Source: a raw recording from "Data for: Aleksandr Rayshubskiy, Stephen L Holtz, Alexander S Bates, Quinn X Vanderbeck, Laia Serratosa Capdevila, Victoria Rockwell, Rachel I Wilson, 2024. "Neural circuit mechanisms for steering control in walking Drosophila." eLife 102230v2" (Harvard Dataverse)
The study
The paper concerns how neural circuits control steering in walking Drosophila. This part of the deposit is two-photon imaging of the central complex: 177 trials from four experimental and four control flies.

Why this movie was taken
It is one routine trial of many (experimental fly 23, trial 20), not chosen for its content. From file labels, GCaMP6f (brighter when calcium rises) is inferred in E-PG compass neurons, and the ATP-gated channel P2X2 in P-EN1 neurons, so that puffs, presumably of ATP, could activate P-EN1; controls lack the P-EN1 driver. The fly is probably tethered on a ball; walking is not shown. Top: green is inferred GCaMP6f, magenta the red detector (source unknown). Bottom: green dF/F of the same field, black-red-yellow-white for 0 to 2.3, relative to each pixel's 20th percentile. Inferred puffs at 2.7, 4.9, 5.1, 5.3, 35.7, 52.1 and 60.0 s. 250 frames, 0.2421 s each, 0 to 60.5 s. Each frame averages 3 volumes of 16 planes (nominal 5 µm step), so depths overlap. Smoothed, with no motion correction, so brain movement can alter dF/F. Neuropil, orientation and scale are not given.

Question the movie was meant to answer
Where and when does the green signal change during the trial, and do any changes relate to the puff times?

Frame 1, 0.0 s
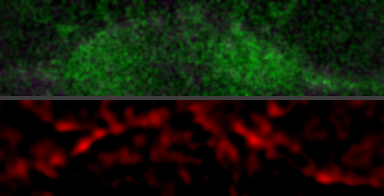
The E-PG compass neurons, inferred to carry the GCaMP6f here, are at low, diffuse activity as the trial opens, before any puff. In the fly central complex, other work shows that E-PG cells tile the ring-like ellipsoid body, where a single "bump" of calcium tracks the fly's heading, and project to the protocerebral bridge and gall (PMC5440168). Bridge-to-ring P-EN neurons combine that heading with turning signals and return excitation to the ring at an offset, so the bump shifts as the fly rotates. Here P-EN1 cells are inferred to carry P2X2, so puffed ATP should depolarize them directly, testing whether driving this shifter input recruits or moves E-PG activity; the first puff is due at 2.7 s.

The GCaMP signal fills two broad, roughly mirror-image mounds of neuropil, with a thin extension from the flank of one. One continuous arch encloses both mounds around a darker centre, so they are probably two sides of an obliquely viewed ellipsoid body, cut off by the field edge, though depths overlap. Calcium sits only modestly above its low-percentile reference in scattered patches, and no single compact bump stands out. The strongest patches follow the mounds' sloping borders and the extension because the brain starts displaced from its usual place, so I treat this as baseline rather than a heading signal.

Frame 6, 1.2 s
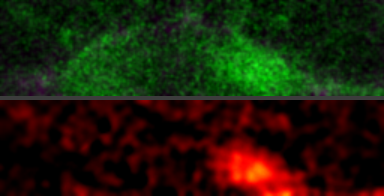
The inferred E-PG neurons in one mound, the one bearing the thin extension, begin a strong calcium rise about 1.5 s before the first listed puff, so ATP driving P-EN1 does not readily explain it. GCaMP is near baseline there at 0.7 s, faintly up at 1.0 s, then brightens sharply across the mound's interior by 1.2 s, down to the edge of the field; the opposite mound does not follow. The brain slips back toward its usual place between 0.7 and 1.0 s, which removes the earlier border streaks. The rise remains when that slip is allowed for, fills the interior and shows in raw fluorescence, so it is probably real activity, though movement in depth remains possible.

The cause is probably ongoing circuit activity, perhaps a heading bump forming or arriving as the fly turns, but walking is not shown. In other work, E-PG activity forms one bump in the ellipsoid body but a pair of bumps, one per side, in the bridge (PMC5440168), so this one-sided rise fits the ring.

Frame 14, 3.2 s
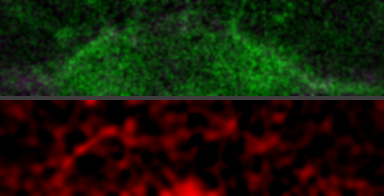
The inferred E-PG neurons in the flank-bearing mound end their calcium event abruptly around the first puff, just as activity appears elsewhere. GCaMP peaks at about 1.5 s, falls to roughly half by 2.2 s, and then holds there until 2.7 s. It drops by half again at 2.9 s and is at baseline by 3.2 s. The first, slower decline began before the puff and needs no ATP; the final collapse follows it.

At the same time a patch of calcium, faint at 2.9 s and brighter at 3.2 s, appears between the mounds at the field edge. This exchange could be P-EN1 drive pulling the bump from the mound toward the gap, or a turn by the fly.

Movement complicates the reading. The brain slides from about 1.5 s and jolts sideways between 2.2 and 2.7 s, before the logged puff, so puff pressure is an unlikely cause, and a thin streak lines the opposite mound's border at 2.9 s. The fall in the mound and the rise in the gap both survive when displacement is allowed for, so they probably reflect activity, but one episode cannot establish a response.

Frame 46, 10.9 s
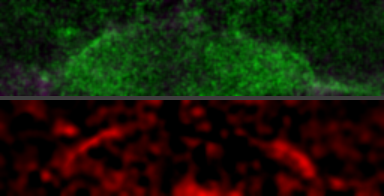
The inferred E-PG neurons show their strongest calcium signal so far during and after the three clustered puffs (4.9 to 5.3 s). The patch between the mounds has nearly gone by 4.6 s. GCaMP rises there again from about 5.1 s and peaks near 6.1 s, when raw fluorescence is about five times its usual level. By 7.0 s it weakens there and extends beneath the flank-bearing mound. By 8.3 s activity is strong at the base of the opposite mound, and it is fading by 9.7 s, with a weaker tail in the gap.

This timing fits ATP-driven P-EN1 cells exciting E-PG neurons and displacing the bump; in other work P-EN activation reliably evokes E-PG calcium (PMC5440168). However, the earlier spontaneous event means one episode cannot establish cause, and fly turning could also move activity.

The bright crescent along the outer rim of the flank-bearing mound is probably activity too. It rises just after the gap, peaks near 6.8 s, and becomes more than twice as bright as any tissue that the small in-plane displacement could bring there, although a shift in depth remains possible. The weaker crescents at 10.9 s come with a slight upward slip, so those may be movement.

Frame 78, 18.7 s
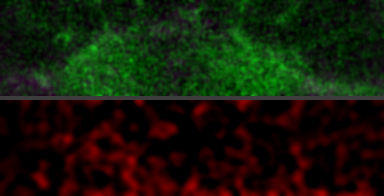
The inferred E-PG neurons stay mostly quiet through this puff-free stretch but produce one clear calcium rise near the field edge without ATP. GCaMP marks a small patch between the mounds at 12.1 s, widens at 13.6 s into a low strip reaching beneath the flank-bearing mound, and fades by 14.8 s. Then, about 11 s after the last puff, it rises sharply between the mounds at 16.3 s and peaks at 16.5 s. By 16.8 s it also spreads along the base of the opposite mound. It returns briefly at 17.5 s and is mostly faint by 18.7 s.

The brain moves little at 16.5 s and the rise survives when that movement is allowed for, so it is probably real. A heading bump may lie mostly outside the field and occasionally reach into it.

Nothing here matches the intensity seen at 5.8 s, but the 16.5 s patch is stronger than the one after the first puff. P-EN1 drive may have strengthened the earlier episodes, yet the circuit can activate this place by itself, so location alone does not identify a puff response.

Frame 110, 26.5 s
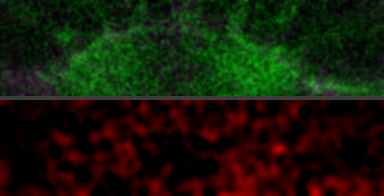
The inferred E-PG neurons remain near baseline through another puff-free stretch, with only weak calcium that shifts from place to place. GCaMP is slightly raised low in the flank-bearing mound at 19.9 s, then along the base of the opposite mound and the gap at 21.4 s, and neither patch persists at 22.6 s. Each is too faint and brief to call a travelling bump.

By 25.3 and 26.5 s the flank-bearing mound is modestly raised through its interior and slightly brighter than its partner in raw fluorescence. Streaks along both mounds' upper borders at 23.8 and 25.3 s suggest brain movement, but they have largely faded by 26.5 s while the interior signal remains. A weak rise in E-PG activity is therefore plausible, perhaps the start of another one-sided event like that before the first puff, though it is far weaker. With the last puff about 20 s earlier, direct P-EN1 drive is an unlikely cause.

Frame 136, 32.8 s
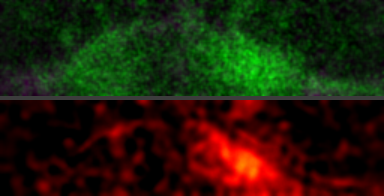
The inferred E-PG neurons in the flank-bearing mound start another strong, one-sided calcium event, about 2.9 s before the next listed puff and more than 27 s after the last. ATP-driven P-EN1 activity is therefore an unlikely trigger. The weak rise I noted at 26.5 s strengthened slightly by 27.5 s but had largely gone by 30.6 s, so it did not build directly into this event. GCaMP there is still near baseline at 31.8 s, then bright through the mound's interior at 32.8 s, while raw fluorescence rises too and the outline hardly moves.

Between 27.7 and 28.4 s the brain makes a sharp sideways jolt like the one around the first puff, but no puff is logged. Activity in the gap does not rise afterward, and the weak signal in the mound does not collapse. Such a jolt alone therefore does not mimic the earlier exchange between mound and gap.

The event resembles the one at 1.2 s, so the circuit probably generates such activity itself, perhaps as a heading bump enters this region during a turn. Any response at 35.7 s must be judged against activity already under way.

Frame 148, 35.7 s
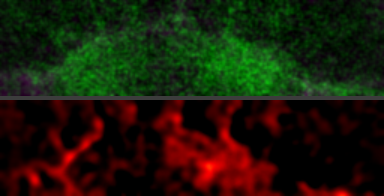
The inferred E-PG neurons in the flank-bearing mound let their spontaneous calcium event subside partly, then hold it, before the puff listed at 35.7 s. GCaMP is strongest at 32.8 s, still fills the mound's interior at 33.8 s, and is clearly weaker by 34.3 to 34.7 s. It then stays at about half its peak or a little more until 35.5 s, so firing probably continues at a reduced rate rather than dying out. ATP did not start the decline. The opposite mound again stays near baseline.

At 35.2 s the remaining signal appears lower, with a strip along the field edge under the flank, and at 35.7 s closer to the gap. This is mostly displacement: the brain slides one way from about 35.0 s and jolts sideways by 35.7 s, and the activity keeps nearly the same place within the mound when that is allowed for. The movement starts more than half a second before the logged puff and resembles the puff-free jolt near 28 s, so it is probably the fly's own movement rather than puff pressure. This frame cannot yet show whether P-EN1 drive recruits E-PG cells.

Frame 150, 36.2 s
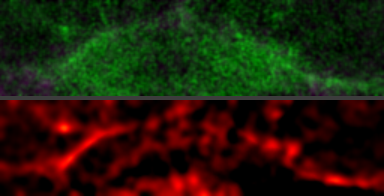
The inferred E-PG neurons in the flank-bearing mound lose the rest of their event within about half a second of the puff, while calcium appears between the mounds. GCaMP in the mound had held at about half its peak, but it breaks up into weak patches by 36.0 s and is near baseline by 36.2 s, and raw fluorescence dims too. This is faster than the decline before the puff.

In the same half second a spot at the field edge in the gap grows into a broader strip reaching under the opposite mound. The same exchange, mound falling as gap rises, followed the 2.7 s puff. It would fit P-EN1 drive exciting E-PG neurons near the gap and drawing the bump there, perhaps with competition silencing the mound, though a turn could do the same and gap patches also arose without puffs.

Movement is a rival, because thin arcs sharpen along both mounds' outer borders and the extension as the brain slips back. However, the gap rise and the loss in the mound both remain when the slip is allowed for, and the similar jolt near 28 s, without a logged puff, was followed by neither.

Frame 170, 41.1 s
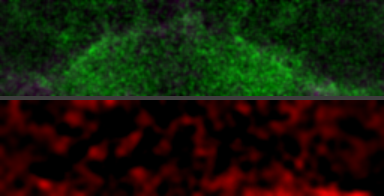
The inferred E-PG neurons between the mounds reach a brief calcium peak about 1 s after the puff. The strip seen at 36.2 s brightens into a compact patch by 36.7 s, when it is roughly two and a half times its usual brightness, then declines and is weak by 37.9 s. It strengthens while the arc on the opposite mound fades, and it is much brighter than neighbouring tissue that the remaining displacement could bring there, which favours activity over movement. The mound, meanwhile, stays at baseline. This fits P-EN1 drive recruiting E-PG cells near the gap, as after the puff cluster, but more weakly.

At 38.4 to 38.6 s a small patch appears at the inner base of the opposite mound, nearly 3 s after the puff, much as one did after the cluster. Here, however, a diffuse rise spreads well outside the mound too, so a background change is likely to contribute, and a travelling bump is only a guess.

E-PG activity is back near baseline by 40.3 s. The weak strip under the flank and extension at 41.1 s comes too late to credit to the puff.

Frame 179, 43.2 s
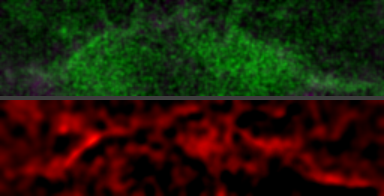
The inferred E-PG neurons show no sustained calcium event here, more than 5 s after the last puff; the clearest change is probably brain movement. GCaMP rises weakly low in the flank-bearing mound at 41.8 s, but this is gone by 42.3 s, so it is at most a brief flicker of activity.

By 42.8 s, within about 0.3 s, streaks sharpen together along the outer borders of both mounds and the extension, while much of the tissue just inside stays at baseline. Neurons in separate regions are unlikely to activate only along edges, and the extension itself now lies farther from the field edge than at 41.1 s. The strip I noted under the extension then probably also came from displaced tissue rather than E-PG activity.

The streaks soften by 43.2 s as a faint patch strengthens on the inner shoulder of the flank-bearing mound. That could be weak E-PG activity, but the shifted brain makes it uncertain. Such movement without a puff means border signals cannot count as evidence of P-EN1 drive.

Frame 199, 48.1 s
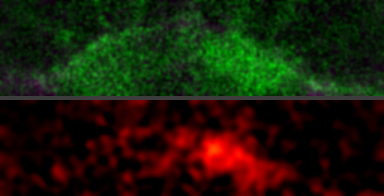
The inferred E-PG neurons in the flank-bearing mound begin a third strong, one-sided calcium event, about 12 s after the last puff and 4 s before the next, so ATP-driven P-EN1 activity is an unlikely trigger. GCaMP is near baseline from 44.0 to 46.4 s, rises weakly in the interior and gap-facing shoulder from 46.7 to 47.1 s, and eases at 47.4 to 47.6 s. It then climbs through 47.9 s, and by 48.1 s it is bright from the inner shoulder down toward the base, while the opposite mound stays low.

Raw fluorescence rises as well, and the border streaks from the earlier movement are absent, so this is probably real activity. The faint shoulder patch at 43.2 s had largely faded by 44.0 s and did not build directly into it, but the weak rise at 46.7 s suggests these cells were already being excited before the event took hold.

The signal is strongest on the mound's gap-facing side, perhaps because a heading bump is entering from there, though the gap itself stays at baseline. Such recurrence without ATP suggests the circuit often activates this region itself, so any change after the 52.1 s puff must be compared with how this event subsides.

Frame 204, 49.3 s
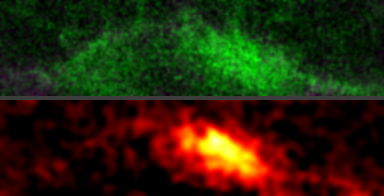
The inferred E-PG neurons in the flank-bearing mound sharply intensify their ongoing calcium event, still without ATP: the last listed puff was over 13 s ago and the next is almost 3 s away. GCaMP does not climb steadily. It dips at 48.4 s, recovers to a moderate level through 49.1 s, then jumps within one frame to a broad band from the gap-facing shoulder down through the interior by 49.3 s. GCaMP6f can rise this fast, so a synchronous burst is plausible, with the earlier dip reflecting uneven firing or movement.

Streaks come and go on the opposite mound's border, and that mound dims slightly at the jump, so a shift in depth may contribute. Yet the large rise in raw fluorescence is interior and one-sided, favouring activity.

The band brightens largely in place and also widens toward the gap, which weakens my suggestion that a bump was entering from there. Local excitation strengthening an existing bump is a reasonable guess. P-EN1 neurons could take part naturally, but this event offers no evidence of P2X2-driven activation.

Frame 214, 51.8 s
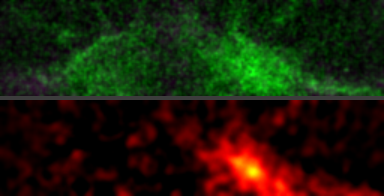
The inferred E-PG neurons in the flank-bearing mound drive their spontaneous calcium event to its peak, then appear to pass activity from the gap-facing shoulder toward the flank and base, all before the 52.1 s puff. After a dip at 49.8 s, GCaMP is brightest near the shoulder at 50.1 to 50.5 s, and the mound as a whole peaks at 50.8 s as activity spreads toward the base. By 51.3 s the shoulder side has faded most, and by 51.8 s only a small, low focus remains bright.

This fits a heading bump moving through the mound as it weakens, probably because the fly turns and shifter neurons such as P-EN1 act naturally. The opposite mound's border shifts and sharpens between frames, so movement may add to the fluctuations. Yet the shift of the focus remains when brain displacement is allowed for, so displacement alone is unlikely.

P2X2 activation cannot explain this shift or the decline so far, so further flankward movement after the puff would be weak evidence of a response.

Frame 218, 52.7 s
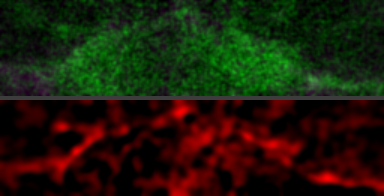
The inferred E-PG neurons in the flank-bearing mound lose the rest of their spontaneous event just after the 52.1 s puff, as activity begins in the gap. GCaMP loses its bright low focus by 52.0 s, so the decline started without ATP, but it then holds at that level through 52.2 s. It falls through 52.5 s to weak patches at 52.7 s, a third of the level half a second before, when raw fluorescence in the two mounds is nearly even.

By 52.7 s calcium also rises in the gap at the field edge. A pause in the mound's decline, then a collapse as the gap rises, also marked the 2.7 and 35.7 s puffs, so P-EN1 drive drawing the bump out of the mound is a reasonable reading. The mound was already fading, however, so its loss alone is weaker evidence than the gap rise.

Streaks sharpen along the opposite mound's border and the extension because the brain jolts again. It starts to slide at about 51.8 s, before the puff, so puff pressure is an unlikely first cause. If the patch strengthens as the streaks fade, as after 35.7 s, activity becomes more likely.

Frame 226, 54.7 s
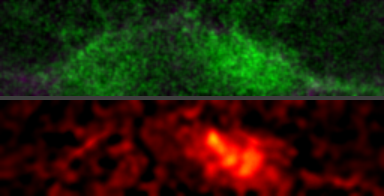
The inferred E-PG neurons in the gap show a brief calcium peak after the puff, then those in the flank-bearing mound start a separate strong event. GCaMP strengthens in the gap at 53.0 s, is compact and brightest at 53.5 s, about 1.2 to 1.4 s after the puff, and has largely faded by 53.9 s. It peaks as the border streaks fade and the brain is back in place, so activity is more likely than movement. All four puff episodes have now been followed by gap activity, and after each of the three isolated puffs the flank-bearing mound fell quiet as the gap rose. That strengthens the case for P-EN1 drive. ATP without P2X2 would need checking in controls, though, and the puff-free patch at 16.5 s was about as strong as this one.

By 54.4 s there is at most a faint rise at the opposite mound's base. The flank-bearing mound then goes from near baseline to a broad interior signal by 54.7 s, with its outline nearly unchanged. This resembles the spontaneous events, and earlier puffs had no such sequel at this delay, so direct P-EN1 drive is doubtful. The bump may have returned from the gap, but no continuous path is visible.

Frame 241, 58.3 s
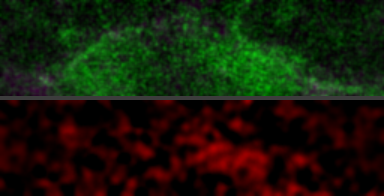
The inferred E-PG neurons in the flank-bearing mound drive their calcium event to a sharp peak, then let it die away in place. GCaMP reaches the top of the dF/F scale by 55.4 s, about 3.3 s after the puff, with raw fluorescence rising too. It drops substantially by 55.9 s, then fades more slowly to a small interior focus at 57.8 s and weak patches by 58.3 s. Indicator decay could account for much of the early drop, but the longer tail suggests firing that tapers off. Unlike the earlier flankward shift, the activity shows no clear travel before it fades.

The low strip beside the extension at 55.4 s and the arc on the opposite mound at 56.4 to 57.1 s are probably brain movement, which cannot easily explain the bright interior. The one-sided pattern matches the spontaneous events. A delayed circuit effect of P-EN1 drive remains possible, but this single late peak cannot establish it. The near-baseline state gives the 60.0 s puff a cleaner start, although the movie ends almost at once.

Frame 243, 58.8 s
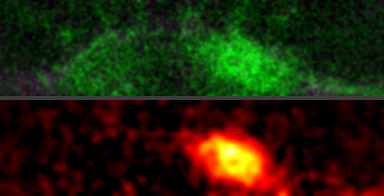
The inferred E-PG neurons in the flank-bearing mound fire again, abruptly and on one side only, about 6.7 s after the last puff and 1.2 s before the next, so ATP-driven P-EN1 activity is an unlikely trigger. GCaMP is still only weakly raised there at 58.6 s, then nears the top of the dF/F scale by 58.8 s. Such a rise within one frame suggests many cells bursting together, probably through recurrent excitation, rather than a bump travelling in; no path from the gap is visible.

Raw fluorescence rises with little change in outline, favouring activity over movement. The opposite mound dims slightly, perhaps through the inhibition that keeps a single bump in other work, though a depth shift could do the same.

This recurrence makes the 54.7 s event more likely to have been spontaneous too. It also overturns my expectation of a near-baseline start for the 60.0 s puff.

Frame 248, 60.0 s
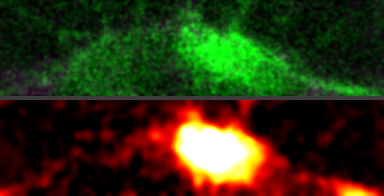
The inferred E-PG neurons in the flank-bearing mound build their event in two bursts, the second the strongest of the trial, and its rise begins before the 60.0 s puff. GCaMP drops clearly at 59.0 s, recovers from 59.3 s and saturates the dF/F scale across the interior by 59.8 s, with a matching surge in raw fluorescence. The event at 48 to 49 s had a similar dip and stronger return, so the circuit probably re-excites the same cells recurrently; the dip remains when in-plane movement is allowed for.

Activity also widens over the gap-facing shoulder toward the top of the arch, while the opposite mound stays low. A local bump growing and shifting slightly is plausible; clipping hides its full height at 60.0 s.

The extension brightens with the mound, to its highest level of the trial. It did so more weakly in earlier events, and the brain is nearly in place, so it probably contains processes of the same active E-PG neurons, perhaps running toward the gall. Puff times are inferred, so a small timing error could matter for the last step, but the onset needs no P-EN1 drive. The gap response seen after earlier puffs peaked about a second later, too late to test before the movie ends.

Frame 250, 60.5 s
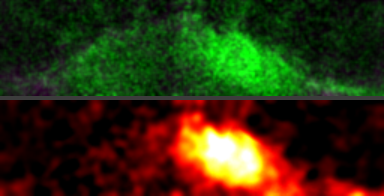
The inferred E-PG neurons in the flank-bearing mound begin to quiet on the gap-facing shoulder, so activity shifts toward the flank and base within half a second of the puff. GCaMP recedes from the shoulder at 60.3 s and falls further by 60.5 s, while the interior stays near the top of the dF/F scale and signal grows toward the base. The brightest raw fluorescence shifts the same way. The brain barely moves, so displacement alone is unlikely. The extension dims with the mound, again as if it carries processes of the same cells.

A heading bump shifting as the fly turns would fit, and P-EN1 drive could contribute. But a similar flankward shift came before the 52.1 s puff, so this one is not evidence of P2X2 activation. No compact gap patch has appeared and the mound has not collapsed, but the earlier exchanges took at least half a second to develop, so the movie ends before that response can be judged. Across the trial, delayed gap activity with a falling mound remains the best candidate puff response, whereas strong one-sided events repeatedly start without ATP.

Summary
In other work, E-PG compass neurons hold one heading bump of calcium in the ellipsoid body, and P-EN neurons shift it as the fly turns (PMC5440168). Here ATP should excite P-EN1 cells through inferred P2X2, with GCaMP6f reporting E-PG activity, probably in an obliquely viewed ellipsoid body.

The inferred E-PG neurons alternated between near-baseline calcium (26.5 s) and strong events confined to the flank-bearing mound. These began near 1.2, 32.8, 48.1, 54.7 and 58.8 s; the last was still strong at 60.5 s. All but the 54.7 s event clearly began without a recent puff, so the circuit probably generates them itself.

Activity also rose in the gap between the mounds after each puff episode (3.2, 5.8, 36.7 and 53.5 s). After the 4.9–5.3 s cluster, it extended beneath the flank-bearing mound and along its outer rim by 7.0 s and was at the opposite mound's base by 8.3 s. The brain jolted near 2.4, 28, 35.6 and 52.4 s, and border streaks mark such movement.

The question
The movie answers where and when clearly, and the relation to puffs partly. The largest changes fill the flank-bearing mound, and most start before a puff or long after one (1.2, 32.8, 48.1, 58.8 s), so direct P-EN1 drive is an unlikely trigger.

Gap activity is the best candidate response. It followed all four testable puff episodes, peaking about 1 s later, and remains when movement is allowed for; randomly shifted puff times rarely do as well. After the three isolated puffs, the mound's remaining activity also collapsed within about half a second. In two trials of another experimental fly, all eight puffs were followed by strong E-PG activity in one place with little movement, while two control trials showed no consistent rise. However, a puff-free gap patch at 16.5 s was as strong as the one at 53.5 s, and puff times are inferred. The 60.0 s puff comes too late to judge. More controls and walking records are needed.

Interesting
1. Around each isolated puff, E-PG activity left the flank-bearing mound as the gap lit up (2.7 to 3.2, 35.7 to 36.2, 52.2 to 52.7 s). P-EN1 drive may relocate the bump, or the fly may have turned. Jolts accompanied all three, beginning slightly before the puff, but a similar jolt near 28 s without a logged puff brought no exchange. My confidence in the exchange is fairly high, in its cause moderate. Aligning many puffs with ball rotation would separate these.

2. Two events dipped, then returned stronger (48.4 to 49.3 s; 59.0 to 59.8 s). Recurrent excitation may re-ignite the same cells. In-plane movement does not explain the dips, but a depth shift could deepen them. My confidence is low to moderate. Faster imaging with a calcium-insensitive marker in the same cells would help; silencing P-EN1 would test its role.

3. As one event waned, its activity moved from the gap-facing shoulder toward the flank and base (50.1 to 51.8 s). This could be a bump shifting during a turn, or unequal decay among neighbouring cells. The shift is fairly convincing; its meaning is not. Comparing its direction and speed with turning over many trials would test this.

